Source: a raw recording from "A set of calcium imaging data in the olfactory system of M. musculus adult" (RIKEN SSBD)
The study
In vivo two-photon GCaMP imaging at several levels of the mouse olfactory system (sensory neuron cell bodies, their axon terminals in glomeruli, mitral/tufted cells), comparing activity during nasal airflow and during odors at several dilutions.

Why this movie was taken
It is one of many recordings, not chosen for what it shows. A tracheotomized living mouse with GCaMP3 (brighter when calcium rises) in mitral/tufted cells, probably their dendrites in glomeruli (inferred), received valeraldehyde 1:100 (inferred from the label 'Var100') for 12 s. Artificial sniffing, one cycle per 0.6 s (inferred). Odor onset, about 55 s, is not recorded but inferred from signal timing in sampled trials, so offset would be near 67 s. Both panels show the same 437 x 24 µm strip, 0.66 µm per pixel. Top: fluorescence. Bottom: dF/F against the mean of 48-53 s, blurred 4 µm: black no change, red +30%, yellow +80%, white +150% or more, blue -25%, cyan -50%. The 263 frames are 0.106 s apart, each the mean of 3 scans, covering 48.0-75.8 s of an 81 s recording. No motion or bleaching correction; detector offset not subtracted; no breathing trace.

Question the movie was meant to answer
Does fluorescence in this strip change around the odor period, and if so where, when and in what direction, and does it follow the sniff cycle?

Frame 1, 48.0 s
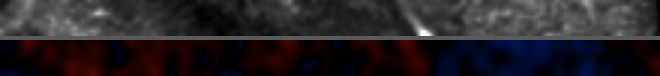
Mitral and tufted cells carry the olfactory bulb's output, and GCaMP3 in them reports calcium that enters when they are excited. Each usually sends one apical dendrite into a single glomerulus, where its tuft receives glutamate from sensory axons that share one odorant receptor. Periglomerular and short-axon cells inhibit both those axons and the tufts, so an odor can excite some glomeruli and suppress others. Airflow alone can also drive the circuit, since many sensory neurons respond to mechanical force as well as to odorants. Because the tracheotomy separates breathing from nasal flow, the artificial sniff sets when stimuli reach the epithelium. Valeraldehyde will test which parts of this strip are driven or silenced.

Now, about 7 s before the inferred odor onset, the cells are in their resting state. Two stretches of mottled neuropil, probably dendritic tufts of different glomeruli, flank a dimmer region crossed by a bright, slender process, perhaps an apical dendrite. Calcium signal is slightly above its pre-odor mean on one side of this process and slightly below it across much of the neuropil on the other. That split may mean glomeruli at different points in sniff-driven or spontaneous activity, but one frame cannot separate this from noise or slight tissue movement.

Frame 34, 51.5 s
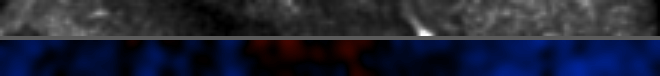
The tufts are at rest only on average: before any odor, both groups take in calcium once per sniff. In the neuropil beyond the bright process, calcium signal swings about 8-10% above and below its pre-odor mean, cresting near 48.1, 48.7, 49.4, 49.9, 50.5 and 51.2 s. The opposite neuropil swings about half as much and crests slightly earlier, by roughly 0.1 s. The 0.6 s spacing matches the artificial sniff, so airflow alone is probably releasing glutamate from mechanically sensitive sensory axons; in other work airflow drives sensory axons in about half of glomeruli (PMC13116878).

The opening split between the two sides is explained by this lead: one group had begun to rise while the other was still low. Now both sit near a trough, and neither drifts from one sniff to the next. The dimmer middle shows no clear pulse, which argues against a uniform brightness change or tissue movement. Different receptors, or different local inhibition, could set the different sizes and timings.

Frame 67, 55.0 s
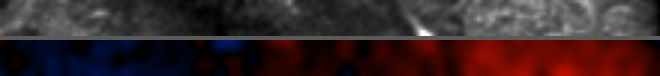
The tufts beyond the bright process have just been excited out of turn, probably by the first valeraldehyde-laden sniff. Through 54.8 s they kept their airflow rhythm, cresting about 5-10% above their pre-odor mean near 53.5, 54.2 and 54.8 s and dipping to about 10% below in between. By 55.0 s they should be sinking toward the next trough; instead their calcium signal stands about 12-18% above the mean, higher than any earlier crest. The likely cause is glutamate from odor-driven sensory axons, which depolarizes the tufts and lets calcium in through NMDA receptors and voltage-gated channels.

The rise fills this mottled neuropil and steps down near its edge, as expected if tufts in one glomerulus, or a few neighbors, share sensory input. The bright process and the dimmer middle rise only weakly, while the far neuropil, which led each airflow pulse, stays near or slightly below its mean. The earliest odor drive is therefore local. Odor onset was itself inferred from signal timing, but arrival against the airflow rhythm makes an ordinary sniff pulse unlikely.

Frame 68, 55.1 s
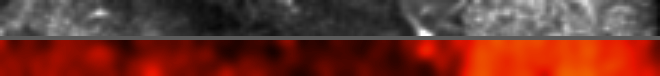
Excitation of the tufts beyond the bright process is building fast, and the opposite neuropil has now joined. Within about 0.1 s, calcium signal in the first group climbs from about 15% to 35-40% above its pre-odor mean, while the far neuropil goes from slightly below its mean to about 10-20% above it, with a few hotter spots. Airflow pulses before this crested near 10%, so the first group has gone well beyond an ordinary sniff response.

The response is graded and staggered, and its order is the reverse of the airflow rhythm, in which the far tufts led by roughly 0.1 s. The lag is thus unlikely to reflect only when air reaches each patch of epithelium; receptor affinity, input strength or local inhibition are likelier. In other work on glomerular interneurons, odor onset spreads over about 150 ms and depends mainly on the glomerulus (PMC6397951). The dim middle rises least, although unsubtracted detector offset shrinks its dF/F. The texture brightens in place, favoring calcium entry over movement, but scattered light from active tufts could add to the weaker rises.

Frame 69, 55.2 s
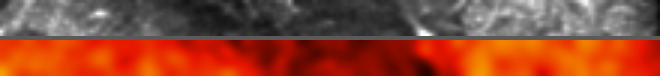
The far neuropil is now being strongly excited, catching up with tufts that responded first. In about 0.1 s its calcium signal jumps from roughly 10-20% to 30-45% above its mean, while the first group gains more slowly, to about 40-50%. The far group's step is about as large as the first group's previous one, so the stagger looks more like a delay of about a frame than merely weaker drive. Sensory axons with different receptors may fire at different points in the sniff, or local inhibition may hold some tufts back briefly; this frame cannot separate these.

Scattered light from the first group cannot explain so large a jump, especially as the middle reaches only about 15-20%. The rise reaches the dim margin of the far neuropil and then falls away, perhaps at a glomerular border. A small patch beside the bright process that rises much less may reflect slight tissue movement rather than suppression.

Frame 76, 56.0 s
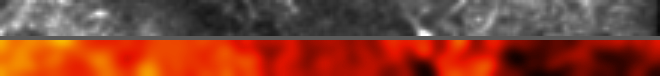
The two sides are now responding in opposite ways: the far neuropil is re-excited by the second sniff while most of the tufts that fired first fall quiet. Calcium signal in the far neuropil peaks near 45% above its mean at 55.3 s, dips to about 25-30% at 55.6 s and climbs to about 50% at 55.9 s, one 0.6 s sniff later, which suggests renewed sensory input.

The first group peaks near 45% at 55.2-55.3 s, pauses at about 30% from 55.5 to 55.7 s as the second sniff arrives, then falls to roughly 5-20%. The second sniff therefore seems to have slowed the decline without re-exciting these tufts. Their input may have adapted, or periglomerular and short-axon cells may be inhibiting it; the signal has not fallen broadly below its mean. A band nearest the bright process, including a curved neurite, held near 40-50% until 55.7 s and is still at about 20-40%, with a sharp edge. The first group was therefore not uniform, and this may be a glomerular border. The texture stays in place, so movement is an unlikely cause.

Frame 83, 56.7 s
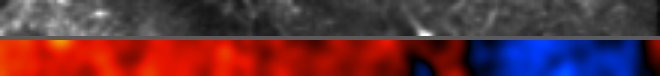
The tufts that fired first are now being suppressed, while the far neuropil keeps responding to the odor. Calcium signal in the first group falls steadily from slightly above its pre-odor mean at 56.0 s, crosses it near 56.2 s and is now roughly 15-25% below. Recovery from excitation alone would be expected to return to the pre-odor rhythm, whose troughs reached only about 10% below. The signal is already lower than that and shows no sniff pulse, so airflow-driven activity has probably been cut. Periglomerular or short-axon inhibition could do this, as could afterhyperpolarization or reduced glutamate release from sensory axons.

The band with the curved neurite also quiets, from about 20-40% to near its mean, later than its neighbor, whereas a sliver at the outer edge stays raised. These borders, and texture that dims in place, suggest glomerulus-specific suppression rather than a focus shift.

The far neuropil dips to about 25-30% at 56.2 s, then peaks again near 50% at 56.5 s. Peaks at 55.3, 55.9 and 56.5 s strengthen the case for sniff-locking.

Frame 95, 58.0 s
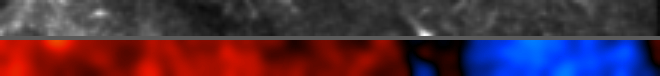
The far tufts keep following the sniff while their suppressed counterparts are held down across sniffs. Calcium signal in the far neuropil climbs to about 40-50% above its mean at 57.1 s, drops to about 25-30% at 57.3 s, recovers to about 40-45% at 57.5-57.8 s and is near 20% now. Peaks still come roughly one 0.6 s sniff apart, so each inhalation probably renews glutamate release and calcium is partly cleared in between. This modulation drops sharply at a border; the adjoining dim middle stays steadier, at about 10-20%, which suggests separate glomerular input rather than scattered light.

In the first group, suppression deepens slowly to about 25% below the mean, and the airflow pulses seen before odor are almost gone. It also extends into the band with the curved neurite, now about 15-20% low. Lasting well over a second, this points to sustained inhibition or reduced sensory input rather than a brief afterhyperpolarization. Odor can lower sensory axon calcium directly in other recordings (PMC7335155), but neither source is visible here.

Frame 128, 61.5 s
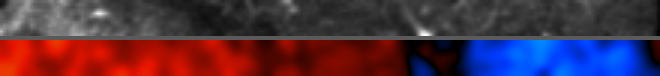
The circuit has settled into a lasting split: the far tufts pulse with every sniff while the first group is held in steady suppression. Calcium signal in the far neuropil crests near 58.3, 58.8, 59.5, 60.0, 60.6 and 61.3 s at about 35-45% above its pre-odor mean, and falls to about 20% between crests. The spacing matches the 0.6 s sniff, and the swing, about 20-25 points, is more than twice this group's airflow pulse before odor. Each inhalation of odor therefore seems to renew glutamate release, and the crests barely shrink here, so there is little adaptation.

The suppressed tufts remain about 25-30% below their mean, with the shallower band beside them about 15-20% low and its borders unchanged. The ripple left in them is only about 1%, in step with the far tufts, and could be scattered light. Such a local plateau, now nearly 5 s long, fits ongoing inhibition or reduced sensory release and argues against bleaching. The odor has thus removed these tufts' response to airflow as well as lowered their calcium.

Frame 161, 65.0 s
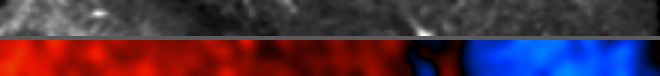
The two glomerular groups hold their opposite states, so odor drive and suppression probably both continue. In the far neuropil, calcium signal crests at 61.9, 62.4, 63.1, 63.6, 64.2 and 64.8 s, still one 0.6 s sniff apart, and is now falling from the last crest at about 20-25% above its pre-odor mean. Inhalation thus keeps pacing these tufts well into the odor.

The pulses are slowly weakening. Across the group, crests slip from about 35-40% to near 30-35%, and troughs from just under 20% to about 15%. Mild adaptation of sensory neurons, presynaptic inhibition of their axons or slow bleaching could each cause so gradual a fall; the outermost tufts still crest near 35-40%, so most of the drive remains.

The suppressed tufts stay about 25-30% below their mean, essentially without those swings. Inhibition or reduced sensory release is therefore sustained across many sniffs, with no sign of rebound yet.

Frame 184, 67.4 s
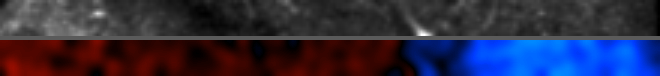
The far tufts keep following the sniff, then lose most of their excitation as the inferred odor offset, near 67 s, arrives. Their calcium signal crests at 65.4, 66.0 and 66.6 s at about 25-40% above its pre-odor mean, strongest at the outer end, with troughs near 10-15%. The next pulse, near 67.1-67.2 s, reaches only about half that height, and by 67.4 s the signal is near 5-10%. Drive was therefore strong until the last full pulse at 66.6 s and failed within about one sniff, as expected if glutamate release falls while odor clears; a single weak sniff could look similar.

The other group stays about 25-30% low, without rebound. The narrow zone beside the bright process and the outermost margin slip further below their mean as the far tufts quiet. Suppression thus does not lift as excitation fades: inhibition may outlast the odor, or sensory release recover slowly. At the margins, slight movement or less scattered light could contribute.

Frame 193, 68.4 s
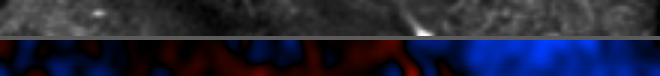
The odor's hold on the circuit is ending: the far tufts have fallen back to airflow-sized pulses, and the suppressed tufts are only now beginning to recover. In the far neuropil, calcium signal drops to its pre-odor mean by 67.6 s. It then ripples by only about 3-5% around that level, with weak crests near 67.8 and 68.4 s, about one 0.6 s sniff apart. That is the size of its pulses before odor, so odor-driven glutamate release has probably largely stopped while airflow still drives a little.

The first group stays about 30% low until 68.2 s, then rises abruptly to roughly 15% low, with its outermost part closer to its mean. Its fine texture brightens in place while the bright process and middle change less, favoring calcium entry over a focus shift. Inhibition lifting, or sensory axons responding again to cleaner airflow, could cause this. Recovery thus lags the loss of far excitation by about a second, or two sniffs, though so short a rise cannot show whether it will last.

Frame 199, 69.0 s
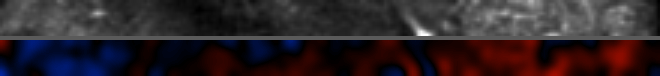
The suppressed tufts are regaining excitability in pulses, probably driven by sniffs that now carry little odor. After the rise at 68.4 s, their calcium signal reaches about 8% below its pre-odor mean at 68.5 s and sinks back to about 15-20% low by 68.8 s. It then jumps to about 5-15% above the mean now, for the first time since early in the odor. These two upswings, one 0.6 s sniff apart, suggest that each inhalation again releases glutamate, the second more effectively as inhibition or sensory fatigue wears off.

The rhythm matches the airflow pulses these tufts showed before valeraldehyde, now riding on a rising floor. Post-inhibitory rebound could add to the second step, which is already larger than a pre-odor pulse. The texture brightens in place, favoring calcium entry, while a narrow strip lags near the mean. The far tufts stay at or about 5-10% below their mean with no matching jump, so this recovery is specific to the other glomerular group.

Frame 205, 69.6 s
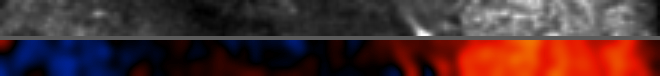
The tufts released from suppression are being driven strongly again, in step with the sniff and already beyond their pre-odor airflow response. After cresting near 15-20% above its pre-odor mean at 69.1 s, their calcium signal falls to slightly below it by 69.4 s, then jumps within 0.2 s to about 30-45% above. Upswings at 68.4, 69.0 and 69.6 s, each reaching higher, come one 0.6 s sniff apart. A fast rise and slower fall fit a burst of glutamate release each inhalation, followed by calcium clearance.

Before odor, airflow alone raised these tufts only about 10% above the mean, so a plain return of airflow drive cannot account for this pulse. Post-inhibitory rebound or disinhibition could enlarge it. Leftover valeraldehyde is another guess: at a falling concentration it might excite the same sensitive receptors that first drove this group, once whatever silenced it has lifted.

The whole group takes part, including the strip that lagged, and the rise steps down at a sharp border. The outermost far tufts stay about 5-10% below their mean, without a matching pulse.

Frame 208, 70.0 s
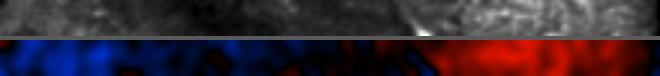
The recovering tufts pass the peak of this sniff-driven pulse and begin clearing calcium. Their signal holds at about 30-45% above its pre-odor mean until 69.8 s, then falls to about 10-25% by 70.0 s, with the outermost margin back near its mean. Glutamate release has probably ended for this sniff, leaving pumps and exchangers to remove calcium, while GCaMP3's own slow unbinding stretches the visible fall.

One 0.6 s cycle earlier, at 69.4 s, this group had sunk slightly below its mean; now it is still well above it. The larger pulse has therefore left calcium uncleared, and the next sniff, if it drives them, would start from a higher floor.

The outermost far tufts remain about 5-15% low and the rest lie within about 5% of their mean. They share the sniff only as a ripple of a few percent, no larger than their airflow pulses before odor. Adaptation after odor, or inhibition from active neighbors, could keep them low. The middle stays near its mean, so a general dimming is not the cause.

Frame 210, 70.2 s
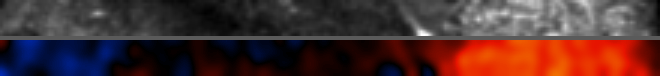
The recovering tufts are driven by another sniff, now starting from a raised calcium floor. Their signal sinks to about 15% above its pre-odor mean at 70.1 s, then jumps in one frame to about 30-45%. Upswings at 68.4, 69.0, 69.6 and now 70.2 s keep the 0.6 s spacing, so glutamate release paced by inhalation is the likeliest cause, although no breathing trace confirms it. The fine texture brightens in place, favoring calcium entry over a focus shift.

The last trough fell slightly below the mean, so calcium left from the previous pulse is now adding to this one, as anticipated. The step itself is no clearly larger than before, so sensory drive may be nearing full recovery, though the peak may not have arrived.

The rise still steps down sharply at the band beside the bright process. The outermost far tufts stay about 5-10% low, while the rest of that group and the middle lie near their mean.

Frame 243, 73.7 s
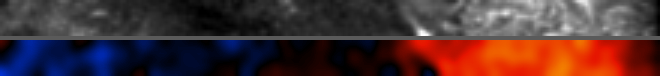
The recovering tufts build up sniff by sniff into strong, rhythmic hyperactivity. Their calcium signal crests at 70.3, 70.9, 71.5, 72.1, 72.7 and 73.4 s, climbing from about 55% to 75% above its pre-odor mean, and the troughs between rise from about 25% to near 40%. The present 40% is one of those troughs. Both crests and troughs level off after about 72 s, so each inhalation's calcium entry seems to be coming into balance with clearance. The band beside the bright process pulses in step, between about 30% and 45%, and the outermost margin swings between about 10% and 30%.

Each pulse spans roughly 35 points, about twice the airflow pulse before odor, so carried-over calcium alone cannot explain the rise: drive or excitability per sniff has grown. Post-inhibitory rebound, disinhibition, recovered and strengthened sensory release, or excitation by a trace of leftover odor could do this.

The outermost far tufts stay about 10% low, with only a ripple of a few percent. Inhibition from the active group or post-odor sensory fatigue could explain this.

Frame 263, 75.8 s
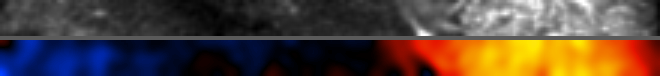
The recovering tufts keep pulsing with every sniff on a raised plateau of calcium. Their signal crests at 73.9, 74.5, 75.1 and 75.7 s at about 70-75% above its pre-odor mean and falls to about 35-40% between, at 74.2, 74.8 and 75.5 s; it is now just past the last crest. The spacing is one 0.6 s sniff, as in the earlier upswings. The outermost margin follows in step and nearly returns to its mean at each trough, so calcium clears almost fully there.

Crests and troughs no longer climb, and both slip by about 5 points: each inhalation's calcium entry now roughly balances clearance, and whatever has strengthened the response may be starting to fade. Rebound, disinhibition or leftover odor could each hold it this far above the pre-odor rhythm.

The outermost far tufts stay about 10-15% low and the rest of that group lies slightly below its mean, with a sniff ripple about half its pre-odor size. Their depression therefore outlasts the recording shown, while the steady middle argues against a general loss of fluorescence.

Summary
Mitral/tufted dendrites receive glutamate from sensory axons in glomeruli, where local interneurons can inhibit them; GCaMP3 reports the resulting calcium. Before odor, two groups of tufts, separated by a dim middle and a bright process, already pulsed with every 0.6 s sniff, by about 9% and 4% either side of their mean. The far group led by roughly 0.1 s. At 55.0 s the other group was excited first, well above its airflow pulses, and the far group followed about 0.1 s later.

They then diverged. The far group pulsed with each sniff, its crests falling slowly from about 45% to 30% above its pre-odor mean, until 66.6 s. The first-responding group fell below its mean near 56.2 s, lost its sniff rhythm and stayed about 25-30% low to 68.2 s, probably through inhibition or reduced sensory release.

After the inferred offset near 67 s, their states reversed. Far tufts returned to their mean and to small, airflow-sized pulses; their outermost part then sank about 10% below. The suppressed tufts recovered in sniff-spaced pulses from 68.4 s, which grew to crests of 70-75% and were still running at 75.8 s.

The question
The movie largely answers this. Fluorescence clearly changes around the odor period, in opposite directions in the two groups: the far tufts rise (55.1 to about 67.4 s), while the first group rises for about a second, is suppressed (56.2-68.2 s) and then overshoots (69.0-75.8 s). The frames at 55.2, 65.0, 69.6 and 75.8 s show this. Texture that stays in place and a middle that returns to its mean argue against movement or bleaching as the main cause.

Fluorescence also follows the sniff cycle: a 0.6 s rhythm is present in both groups before odor, in the far group throughout it, and strongly in the other group afterwards. Three repeat trials show the same sequence, and their onset and recovery times shift by up to about 0.2 s together with each trial's sniff phase. The repeats and the pre-odor rhythm make an ordinary airflow response unlikely. Still, there is no breathing or valve trace, the onset time was inferred from such signals, and no trial with a blank stimulus was examined.

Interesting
First, the group that lags in airflow leads in odor. High receptor affinity in that glomerulus could bring its tufts to threshold earlier in the sniff; stronger input or slower inhibition could too. Confidence in the reversal is high, since all four trials show it, but low for the cause. Imaging sensory axon terminals at several dilutions would test it.

Second, that same group fires for about a second, loses even its airflow rhythm, and ends far above its pre-odor level. Lateral inhibition is one explanation: a model and imaging elsewhere tie rising-then-falling tuft responses to sensitive inputs overtaken by inhibition from other glomeruli (PMC11908152). Silencing of the sensory neurons by strong odor is another. The overshoot could be rebound, disinhibition or a trace of leftover odor, which others have suspected after stimulation (PMC6597857). Confidence is high for the sequence, low for the mechanism. Longer recording, axon imaging, a blank trial and blocking GABA receptors would separate these.

Third, the outermost far tufts sink about 10% below their mean while the others are hyperactive. Lateral inhibition or sensory fatigue could explain this; confidence is moderate for the dip and low for its cause. Silencing the active glomerulus after odor would distinguish them.

